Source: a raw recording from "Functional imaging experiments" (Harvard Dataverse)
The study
27 tethered flies, each expressing GCaMP6s and tdTomato in one mushroom body output neuron type (MBON03, MBON04 or MBON22), were imaged by two-photon microscopy in five 5-minute trials: alone, before, during, and 1 h and 2 h after a second fly entered the arena.

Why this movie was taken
It is one recording of many, trial 2 of 5 for one MBON04 adult female, inferred from its file label to be group-housed. She is head-fixed on an air-supported ball; the second fly is in a waiting room, out of sight. The first, alone trial is the control. Three panels show one field, a single plane of MBON04 neurites: top, GCaMP6s (green, calcium); middle, GCaMP6s dF/F, black (0 or less) through purple and orange to pale yellow (2 or more), F0 being each pixel's 20th percentile, with dim pixels damped; bottom, tdTomato (magenta, calcium-insensitive). 300 frames, 1.00 s apart, 0 to 300.6 s, each the mean of 8 raw frames; 0.311 µm/pixel; orientation unknown. No timed stimulus; walking is not shown. Aligned on tdTomato, smoothed, exposed edges filled by reflection. Focal drift, deformation and bleaching are uncorrected, so changes shared with tdTomato may not be calcium. The authors excluded the first minute, as scanning onset appeared to affect fluorescence.

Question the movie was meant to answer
What is the calcium activity of MBON04 neurites, over time and across the field, while the second fly is out of sight?

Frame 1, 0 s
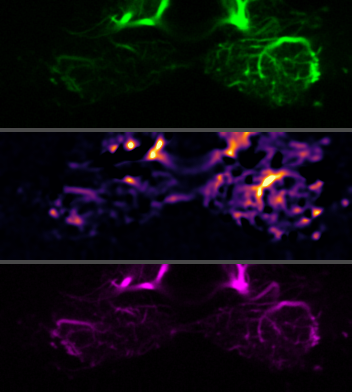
MBON04 neurons are mushroom body output neurons whose dendrites, from anatomical work, lie in the β′2 compartment at the medial end of the horizontal lobes and whose projections reach both hemispheres. They are reported to be glutamatergic. Kenyon cells drive them, and local dopaminergic neurons can change the strength of that input with experience, so their output can carry learned value. This trial probes their ongoing activity with a fly nearby but unseen, for comparison with the alone trial.

The neurons form two networks of fine neurites, probably either side of the midline, with thick processes above each and thin fibres crossing between them. Which branches are dendrites or axons cannot be settled from this plane. The arching neurite and mesh on one side carry much more GCaMP6s than their counterparts, although tdTomato is more nearly matched. That could mean higher resting calcium there, or unequal reporter expression or depth.

The dF/F signal is already raised in patches, strongest on the inner shoulder of that arch and in the thick processes. Calcium may be elevated locally, but low patches sit right beside high ones, as a slight plane shift would produce, and this is the unreliable scanning-onset period. A single frame cannot establish firing.

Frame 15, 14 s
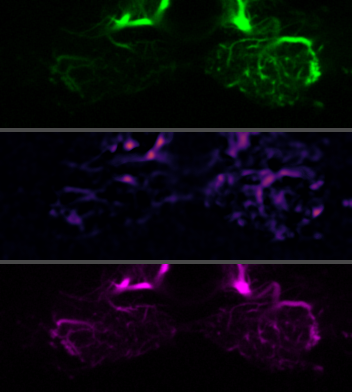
The MBON04 neurites carry a small calcium-like rise in the first seconds, which is already fading before the imaging plane moves. GCaMP6s relative to tdTomato climbs by about 7% in the brighter network and 15% in the dimmer one by 2 s, then falls back by about 8 s while the same tdTomato branches stay in plane. A decay over several seconds suits GCaMP6s. However, the same rise opens this fly's other four trials, so scanning onset probably triggers it, either as a response to the laser or as a change in the reporter.

From about 9 s dF/F falls more steeply, and here tdTomato changes too: the inner limb of the arch fades in both reporters, while a hooked branch above it and fine fibres in the mesh become clearer. The plane has probably shifted in depth, perhaps because the brain moved or settled in the head-fixed fly. GCaMP6s relative to tdTomato keeps falling to 14 s in both networks, so a real decline continues beneath the shift.

The inner-shoulder peak is therefore partly a matter of plane. The GCaMP6s difference between the two sides persists in the new plane, so the first plane's depth alone is a less likely explanation.

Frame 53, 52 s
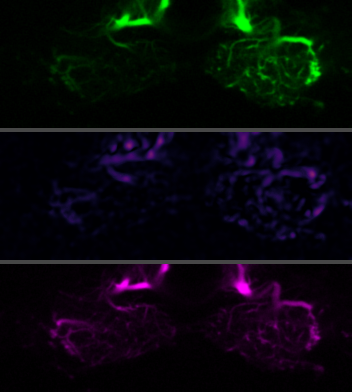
The MBON04 neurites show a modest calcium rise that builds from about 38 s, peaks near 44 s and is gone by 52 s, in both networks together. At 46 s, just past the peak, GCaMP6s in the brighter and dimmer networks is about 12% and 20% higher than at 36 s, when nearly the same tdTomato branches were in plane and tdTomato itself differed by only 1%. It rises through the mesh, the arch and the hooked branch, but not in the thick processes. A shared increase in Kenyon cell drive is plausible. MBON04 neurons send dense axons to both hemispheres (PMC4273437), so activity in either neuron could also appear on both sides. GCaMP6s decay allows the fall by 52 s.

Brain movement is superimposed. At 20, 27 and 39 s, dF/F rises in the same patches, mainly the arch's inner shoulder and the thick processes, beside low neighbours. That fits a plane returning to an earlier depth, so the shift looks like back-and-forth movement rather than one-way settling. All this falls in the excluded first minute, and nothing ties it to the unseen fly.

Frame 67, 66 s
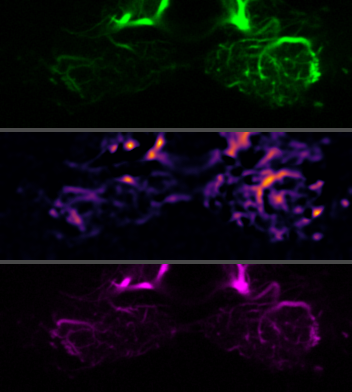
The MBON04 neurites show a clear calcium rise here, laid over a return to an earlier depth. At 54 s dF/F is still low; from 57 s the arch's inner limb reappears in both GCaMP6s and tdTomato, while the stalk joining the hooked branch to the arch fades. The inner-shoulder and thick-process patches then brighten beside low neighbours, as a returning plane would produce. Because this back-and-forth movement continues past the first minute, scanning onset alone cannot explain it; the fly's own movement may.

The calcium rise comes a little later, mostly between 60 and 63 s, and holds to 66 s. At nearly the same depth, GCaMP6s is 16% higher at 63 than at 59 s in the brighter network and 20% higher in the dimmer one, against 3 to 4% for tdTomato. Both networks take part, which suits an increase in shared Kenyon cell drive or activity carried by MBON04's bilateral axons. The thick processes gain little relative to tdTomato, so their dF/F mainly follows the plane.

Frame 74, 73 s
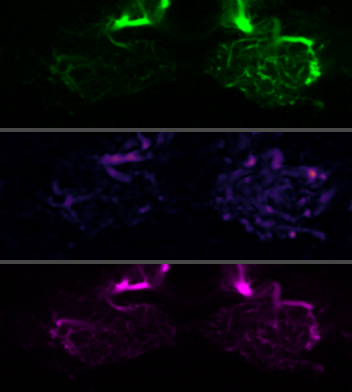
The MBON04 neurites hold raised calcium until about 70 s, then lose it as the plane also moves, so the collapse in dF/F has two causes. From 66 to 70 s GCaMP6s relative to tdTomato stays high in both networks. By 73 s it has dropped by about 10% in the brighter network and slightly more in the dimmer one, a pace GCaMP6s decay allows, as expected if input to the neurons eases.

Between 71 and 73 s the arch's inner limb and the fibres crossing between the networks also fade in both reporters, while the stalk joining the hooked branch to the arch returns, as at the earlier alternate depth. This explains the abrupt loss of the bright inner-shoulder and thick-process patches. The weak, even dF/F left through the mesh at 73 s is probably the tail of the calcium rise. F0 probably reflects times when the patchy neurites were out of plane, which would inflate their dF/F whenever they return.

GCaMP6s remains bright in the mesh inside the arch, so low dF/F does not mean these neurites are silent. The GCaMP6s difference between sides persists again.

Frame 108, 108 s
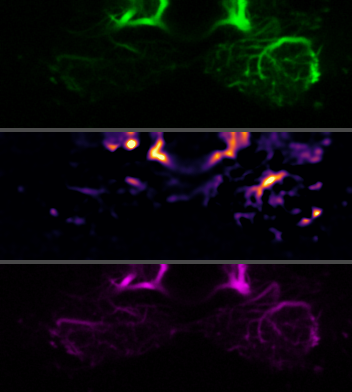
The MBON04 neurites finish their earlier calcium decline by about 80 s, stay low, and give one brief new rise at about 93 to 95 s. At nearly the same depth, GCaMP6s at 93 s is 18% higher in the brighter network and 21% higher in the dimmer one than at 90 s, while tdTomato rises only 2 to 4%. It fades within about 5 s, so the weak, even dF/F through the mesh at 97 s is probably its tail. A short burst of shared Kenyon cell drive would fit. Both networks then sit at a low level from about 101 s.

The strongest dF/F so far, at 108 s, is not calcium: GCaMP6s relative to tdTomato is scarcely raised. The arch's inner limb partly returns by 84 to 90 s, recedes by 97 to 102 s, then curls fully into view by 108 s in both reporters, and the brightest dF/F follows these newly sectioned branches while much of the mesh stays low. This deeper excursion also reveals the thick processes extending toward each other, with a faint bridge between them, consistent with MBON04's known projections to both hemispheres.

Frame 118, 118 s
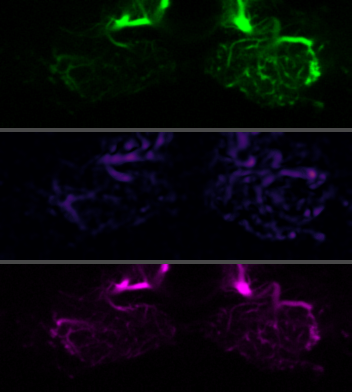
The MBON04 neurites show a clear calcium rise at 110 to 113 s, just after the deep excursion reverses. From 108 to 110 s the thick processes pull back, the bridge between them is lost, and their dF/F collapses too abruptly for GCaMP6s decay alone to be likely; that part is brain movement.

From 108 to 112 s, GCaMP6s then climbs through the arch, the hooked branch and both meshes. Compared with 107 s, at nearly the same depth, it is about 24% higher in the brighter network and 43% higher in the dimmer one, while tdTomato is only 3 to 5% higher. The dimmer network therefore responds at least as strongly in proportion, although it looks weak because its baseline is low. Increased Kenyon cell drive reaching both sides, or activity spreading through bilateral axons, is plausible. That it follows the jump may mean that both accompany a movement by the fly, but one case cannot show this.

The signal subsides over several seconds. By 118 s the inner limb has receded and the stalk to the hooked branch is back, and the weak, even dF/F that remains is probably decaying calcium seen at this other depth.

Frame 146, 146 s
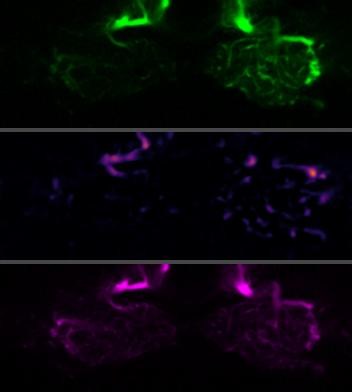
The MBON04 neurites show another calcium rise near 131 s, then settle to a quiet level while the brain moves between depths. GCaMP6s flickers up at about 126 s, then peaks in both networks at 130 to 132 s. At nearly the same depth it is about 14% above its 121 s level in the brighter network and 16% above in the dimmer one, while tdTomato differs by 2% or less. The arch's inner limb and the fibres crossing between the networks strengthen in tdTomato too, so the peaks on that limb mix calcium with sectioning. By 135 to 137 s the rise has gone, a pace GCaMP6s allows.

At 141 and 146 s, dF/F shrinks to isolated spots, mainly the arch's outer corner, the tip of the adjacent thick process and the opposite thick process. A branch joining that opposite process, and the stalk to the hooked branch, are clearer in both reporters or in tdTomato, so these spots probably mark newly sectioned neurites while calcium is low.

Both networks are lower in GCaMP6s relative to tdTomato at 146 than at 118 s, by about 3% and 10%. The opposite network's dimming is therefore probably a modest real fall in calcium.

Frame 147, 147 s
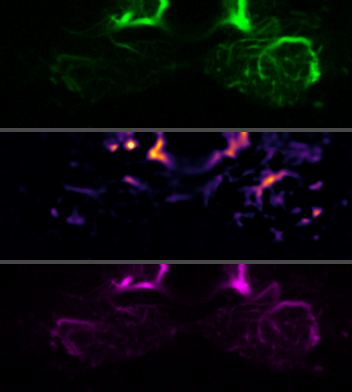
The MBON04 neurites are swept from one depth extreme to the other within about 1 s, so this burst of dF/F is better explained by brain movement than by calcium. The arch's inner limb reappears in both GCaMP6s and tdTomato and the stalk to the hooked branch is lost. The thick processes extend toward each other, joined by a faint bridge in GCaMP6s with a trace in tdTomato. The highest dF/F marks these newly sectioned parts, while much of the mesh stays low, as at 108 s. Increased Kenyon cell drive would not bring new branches into tdTomato.

A shift this abrupt suits a movement by the fly, perhaps a postural or proboscis movement, better than slow settling, but her behaviour is not shown.

Across the jump, GCaMP6s relative to tdTomato changes by no more than about 4% in either network. The neurites therefore stay at their quiet calcium level, and the movement brings no immediate response.

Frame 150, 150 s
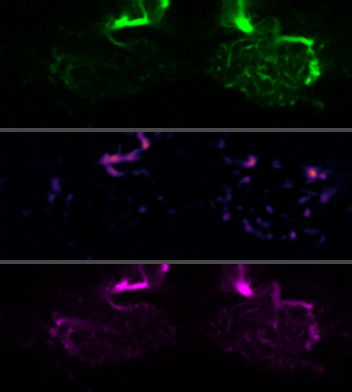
The MBON04 neurites return to the depth extreme they held just before the 147 s jump, again with no secure calcium event. The return comes in two steps. By 148 s dF/F in the thick processes and the bridge between them drops sharply, while the arch's inner limb remains; little changes to 149 s. Then by 150 s the limb leaves the plane in both reporters, and the stalk to the hooked branch and the branch joining the opposite thick process reappear.

The isolated dF/F spots of 141 and 146 s come back with this depth, on the arch's outer corner and both thick processes. That supports reading them as newly sectioned neurites. An excursion that reverses within about 3 s suits a brief movement by the fly, followed by recoil of the brain.

The opposite mesh is clear again in tdTomato but still dim in GCaMP6s, so loss from the plane alone does not explain its dimness; low calcium or weaker GCaMP6s expression remains possible.

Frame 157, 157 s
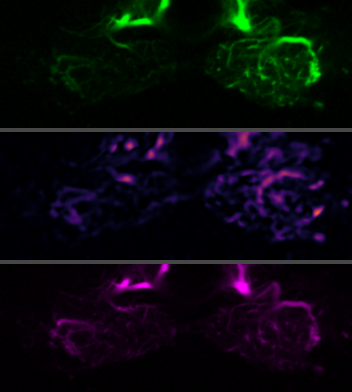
The MBON04 neurites jump planes again and then show a real calcium rise. They hold the previous depth extreme until 152 s, with only flicker in dF/F. Within about 1 s, the arch's inner limb then enters the plane in both GCaMP6s and tdTomato and the stalk to the hooked branch is lost. The dF/F peaks on the inner shoulder and thick processes at 153 s are best explained by this movement, because GCaMP6s relative to tdTomato is still at its quiet level in both meshes.

From 154 to 157 s, dF/F spreads through the mesh inside and beside the arch and into the opposite network. At 157 s GCaMP6s is about 13% above its 153 s level in the brighter network and 21% above in the dimmer one, while tdTomato rises only 2 to 3%. A comparison with 148 s, at a closer depth, gives nearly the same result. A gradual increase in Kenyon cell drive reaching both networks is therefore plausible. The inner shoulder does not exceed its 153 s level because it is leaving the plane as calcium climbs.

The opposite network's GCaMP6s recovers along with the other network, so its recent dimness was at least partly low calcium. The persistent difference between sides remains unresolved.

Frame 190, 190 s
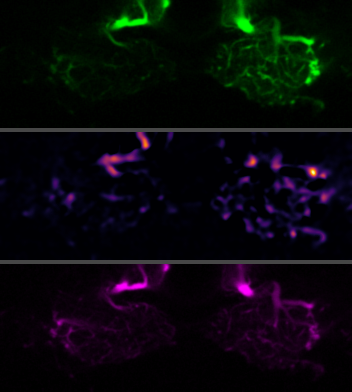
The MBON04 neurites hold raised calcium for many seconds here, let it fall, and show a second, shorter rise, while brain movement changes the pattern on top. GCaMP6s relative to tdTomato stays high in both networks to about 168 s. At a nearly matched depth it is then 11% higher in the brighter network and 27% higher in the dimmer one than at 149 s, with tdTomato equal. It declines to about 180 s, rises again around 182 to 187 s, and is low once more by 190 s. Sustained Kenyon cell drive that wanes and briefly returns would fit.

The local dF/F pattern mostly follows depth. At 163 s the inner shoulder and thick processes strengthen as the arch's inner limb comes further into plane. By 173 s that limb has gone and the stalk to the hooked branch returns. At 190 s dF/F breaks into isolated spots, strongest at the arch's outer corner, as the stalk reaches into the mesh in tdTomato and the branch joining the opposite thick process becomes clear in both reporters.

The opposite mesh rises and dims with the brighter network, so its fluctuations mainly report shared calcium rather than neurites with different reporter ratios.

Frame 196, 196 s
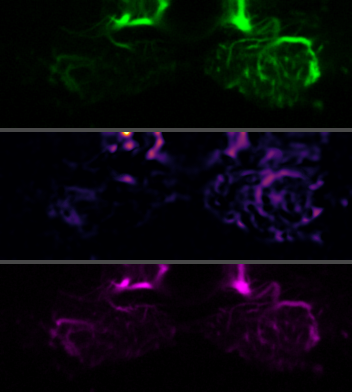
The MBON04 neurites show no secure calcium event here; brain movement brings the arch's inner limb partly back into the plane. Until 193 s they hold the previous depth, and dF/F in the same spots only flickers. By 194 s those spots fade, the branch joining the opposite thick process is lost and the stalk to the hooked branch weakens, in tdTomato as well as GCaMP6s, so the drop marks neurites leaving the plane, not falling calcium.

From 194 to 196 s, dF/F climbs along the inner shoulder and limb and through the mesh they enclose, but barely in the opposite mesh. The limb strengthens in tdTomato too, so continued drift is the simpler explanation, although a small one-sided rise in Kenyon cell drive could add to it. The thick processes do not reach toward each other, so this is a milder excursion than at 108 or 147 s. The strongest dF/F lies at the field edge, where alignment makes it unreliable.

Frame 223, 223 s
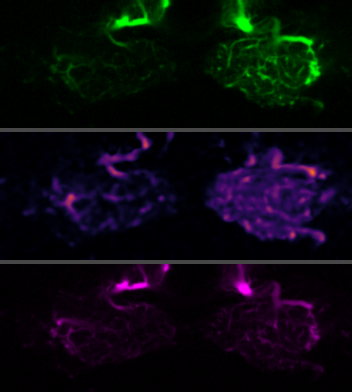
The MBON04 neurites now show the sharpest calcium rise so far, after the largest brain movement so far. At 207 s the plane is thrown for about 1 s to a depth not otherwise seen. The bridge between the thick processes becomes the brightest structure in the field in both GCaMP6s and tdTomato, with a second fibre arching across below it, and both recede by 209 s. This is direct evidence that the labelled neurites cross between the hemispheres. Once the plane has largely recoiled, GCaMP6s climbs in both networks to 213 s, then eases by 219 s.

From 219 s the second and larger rise begins, and most of it comes within about 2 s. By 223 s, with nearly the same tdTomato branches in plane, GCaMP6s is up by about a quarter in both networks (27% and 24%), against 2 to 4% for tdTomato. It involves almost the whole mesh, the arch and the hooked branch. The thick processes change little, so the signal belongs mainly to the finer neurites. A strong, broadly shared Kenyon cell drive is plausible; activity carried by MBON04's bilateral axons could also spread it. Nothing links this rise to the unseen fly.

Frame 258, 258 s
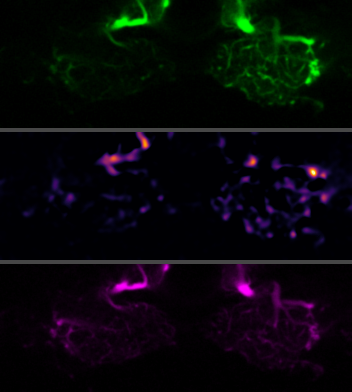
The MBON04 neurites keep their calcium high for most of this interval, in the longest episode of the recording so far. GCaMP6s relative to tdTomato stays near its peak in both networks to about 231 s, dips partway at 232 to 239 s, rises again to a second peak at 240 to 244 s, and has largely decayed by 249 s. At 241 s, compared with 214 s at nearly the same depth, GCaMP6s is 16% higher in the brighter network and 27% higher in the dimmer one, with tdTomato unchanged. Two waves about 15 s apart suggest that shared Kenyon cell drive, or the fly's general state, rose, eased and rose again.

Brain movement changes which parts show it. At 229 and 241 s the hooked branch and the branches below it stand out as the arch's outer-corner spot is lost; at 235 s that spot returns as the stalk to the hooked branch comes into plane.

From 246 to 258 s, GCaMP6s falls a further 12% and 16% in the two networks while tdTomato changes by about 1%, so the fall through the mesh is a real calcium decline. The outer-corner spot strengthens at the same time because the stalk and a side branch that joins it move further into the plane.

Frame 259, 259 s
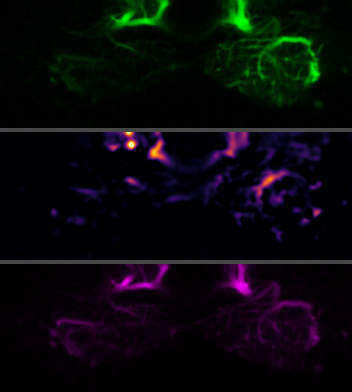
The MBON04 neurites are thrown from one depth extreme to the other within about 1 s, as at 147 s, so the new dF/F peaks are better explained by brain movement than by calcium. The stalk to the hooked branch leaves the plane and the arch's inner limb enters it, in both GCaMP6s and tdTomato. The thick processes change shape in both reporters and extend toward each other, with a faint bridge in GCaMP6s. The highest dF/F marks these newly sectioned parts and the inner shoulder, while the outer-corner spot vanishes and much of the mesh is low. Increased Kenyon cell drive would not rearrange tdTomato this way.

The repeat of this abrupt jump suggests intermittent movements by the fly, probably postural, though her behaviour is not shown.

GCaMP6s relative to tdTomato changes by only about 6% in the brighter mesh and not clearly in the opposite one, so the two networks remain close to the low level they had reached by 258 s.

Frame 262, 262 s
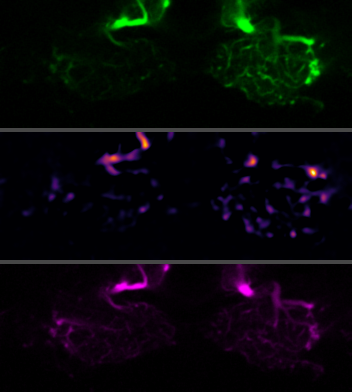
The MBON04 neurites recoil to the opposite depth extreme within about 3 s, as after the 147 s jump, so the changing dF/F follows brain movement, with no calcium event. By 260 s the arch's inner limb has largely left the plane in both reporters and the bridge between the thick processes is lost. Their dF/F drops too abruptly for GCaMP6s decay alone to be likely. At 260 s dF/F is weak through the mesh, with the stalk to the hooked branch already returning, so the neurites pass through intermediate depths on the way.

From 261 to 262 s, spots strengthen at the arch's outer corner, in both thick processes and across the mesh, with faint ones in the opposite network. The stalk and the branch joining the opposite thick process sharpen in tdTomato at the same time, and GCaMP6s relative to tdTomato does not rise in either network, so continued settling explains the spots and increased Kenyon cell drive does not. The opposite mesh is clear again in tdTomato but dim in GCaMP6s, slightly below its 258 s ratio, as expected if its calcium has finished falling.

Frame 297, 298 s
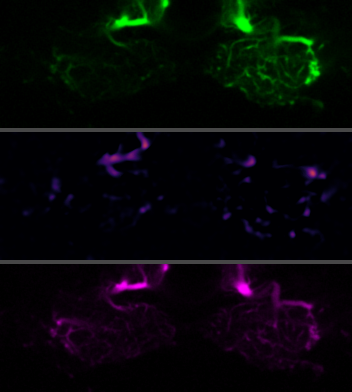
The MBON04 neurites stay at a quiet, nearly steady calcium level here while brain movement carries them between depths. At 268 s the arch's inner limb is back in both GCaMP6s and tdTomato and the outer-corner and mesh spots are mostly gone. At 274 s dF/F is weak and even. By 279 s the stalk to the hooked branch is clear and the spots return in nearly their 262 s places and strengths, holding through 286 s. The cycle then repeats: inner limb at 292 s, faint spots at 298 s as the stalk comes back into plane.

Such reproducible patterns suit returning planes better than renewed Kenyon cell drive, and GCaMP6s relative to tdTomato varies by only a few percent in both networks, far less than in the 220 to 249 s episode. dF/F is somewhat lower at 292 than at 268 s, but GCaMP6s and tdTomato both fall by 1 to 4%, so bleaching or a slight depth difference is enough to explain it.

The opposite mesh stays dim in GCaMP6s at both depths while its tdTomato remains clear, so depth alone probably does not explain that dimness; low calcium or weaker GCaMP6s expression remains possible.

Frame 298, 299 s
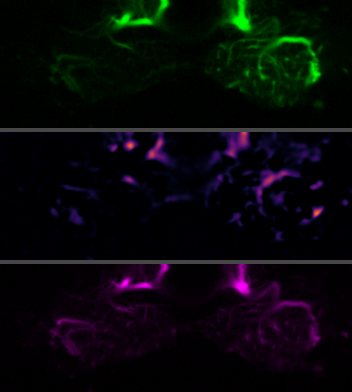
The MBON04 neurites are thrown once more from one depth extreme to the other within about 1 s, a movement of the brain with no clear calcium event. The stalk to the hooked branch leaves the plane, while the arch's inner limb and the oblique part of one thick process enter it in both GCaMP6s and tdTomato. dF/F moves with them: the outer-corner spot vanishes, and new peaks mark the inner shoulder, the thick processes and, faintly, the bridge and crossing fibres. Much of the mesh stays low, as at 147 and 259 s, and GCaMP6s relative to tdTomato shifts by about 5% or less in either network, so a burst of shared Kenyon cell drive is a poor fit, though a small local rise could be hidden.

This repeat strengthens the case for intermittent movements by the fly, but nothing links them to the unseen fly. The side-to-side GCaMP6s difference in the meshes persists and remains unexplained.

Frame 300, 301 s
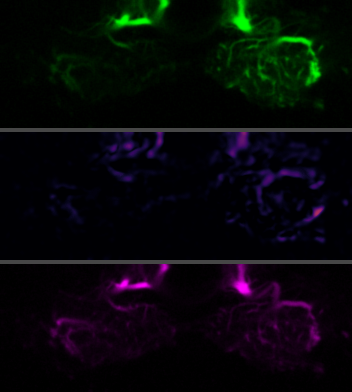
The MBON04 neurites end the trial with falling dF/F that reflects brain recoil after the last jump, not falling calcium. By 300 s dF/F dims along the arch's inner shoulder and limb, in the thick processes and in the crossing fibres as tdTomato shifts back toward an intermediate depth. By 301 s the inner limb weakens in GCaMP6s and the stalk to the hooked branch reconnects with the arch in tdTomato, as after the 147 and 259 s jumps. Over the same frames GCaMP6s relative to tdTomato does not fall in either mesh; it ends about 4% higher in the brighter network and 2% higher in the dimmer one. A spot low on the arch's outer limb brightens too. A slight calcium rise may therefore be starting, but it is too small and too late to judge.

Across this trial, depth sets which local spots of dF/F light up, while GCaMP6s through both meshes, compared with tdTomato, shows repeated calcium rises, the largest from 220 to 249 s. Nothing shows a response to the unseen fly.

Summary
MBON04 neurons are mushroom body output neurons, one per hemisphere, with sparse dendrites in β′2mp and dense axons to both hemispheres (PMC4273437). Kenyon cells drive them, and dopaminergic neurons can change the strength of that input, so their output can carry learned value. Two processes overlap in this trial. Brain movement decides which neurites are in plane: the arch's inner limb and the bridge between the thick processes appear at one extreme (108, 147, 259, 299 s, and most strongly at 207 s), the stalk to the hooked branch at the other (146, 190, 258 s). Jumps take about 1 s and often recoil within seconds. These cause most local dF/F spots.

Beneath this, calcium in both meshes, the arch and the hooked branch rises and falls together. After the first minute, GCaMP6s rises at about 61–71, 93–97, 109–115, 130–133, 156–172, 182–187 and 208–213 s, by roughly 10–20% in the brighter network and often more in the dimmer one. The largest episode runs from 220 to 249 s, peaking near 226 and 243 s. Comparisons between frames at nearly matched depth show only small tdTomato changes. The thick processes take little part.

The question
While the second fly was out of sight, MBON04 neurites showed recurrent calcium rises lasting about 5 to 30 s, nearly synchronous across the two networks and separated by quieter periods, as at 137–153 and 262–298 s. At 223 s GCaMP6s was about a quarter above its 219 s level in both networks, with 2–4% change in tdTomato. dF/F alone misleads, because depth makes its brightest spots. There is no evidence that calcium runs down: from 157 to 301 s, at a similar depth, tdTomato fell 16% and GCaMP6s 12–16%, as bleaching would produce. The same fly's alone trial shows fluctuations of similar size, so this one fly gives no sign of a response to the unseen fly. What drives the rises is not shown.

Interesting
1. Calcium rises and falls almost identically in both hemispheres. Shared Kenyon cell input or MBON04's bilateral axons could do this. The synchrony is clear; its cause is not. Silencing or labelling only one MBON04 neuron would separate these.

2. Some rises follow abrupt brain jumps within seconds (108, 153, 207 s), others do not (147, 259 s), and across this trial the link is no better than chance; in the alone trial it looked stronger. In other work, several dopaminergic neurons innervating the mushroom body are active during walking (PMC10168698), and glutamatergic output neurons can promote wakefulness (PMC4637407), so the rises may reflect movement or arousal. This is a guess. Synchronised video of legs, proboscis and ball, with volumetric imaging, would test it.

3. One mesh has about four times the GCaMP6s of the other relative to tdTomato, and this holds in all five trials, while the unsaturated parts of the thick processes are nearly matched. A stable difference confined to the fine neurites fits passing activity poorly. Resting calcium, or the mix of neurites each reporter labels, could differ. Calcium saturation followed by reporter staining would tell.

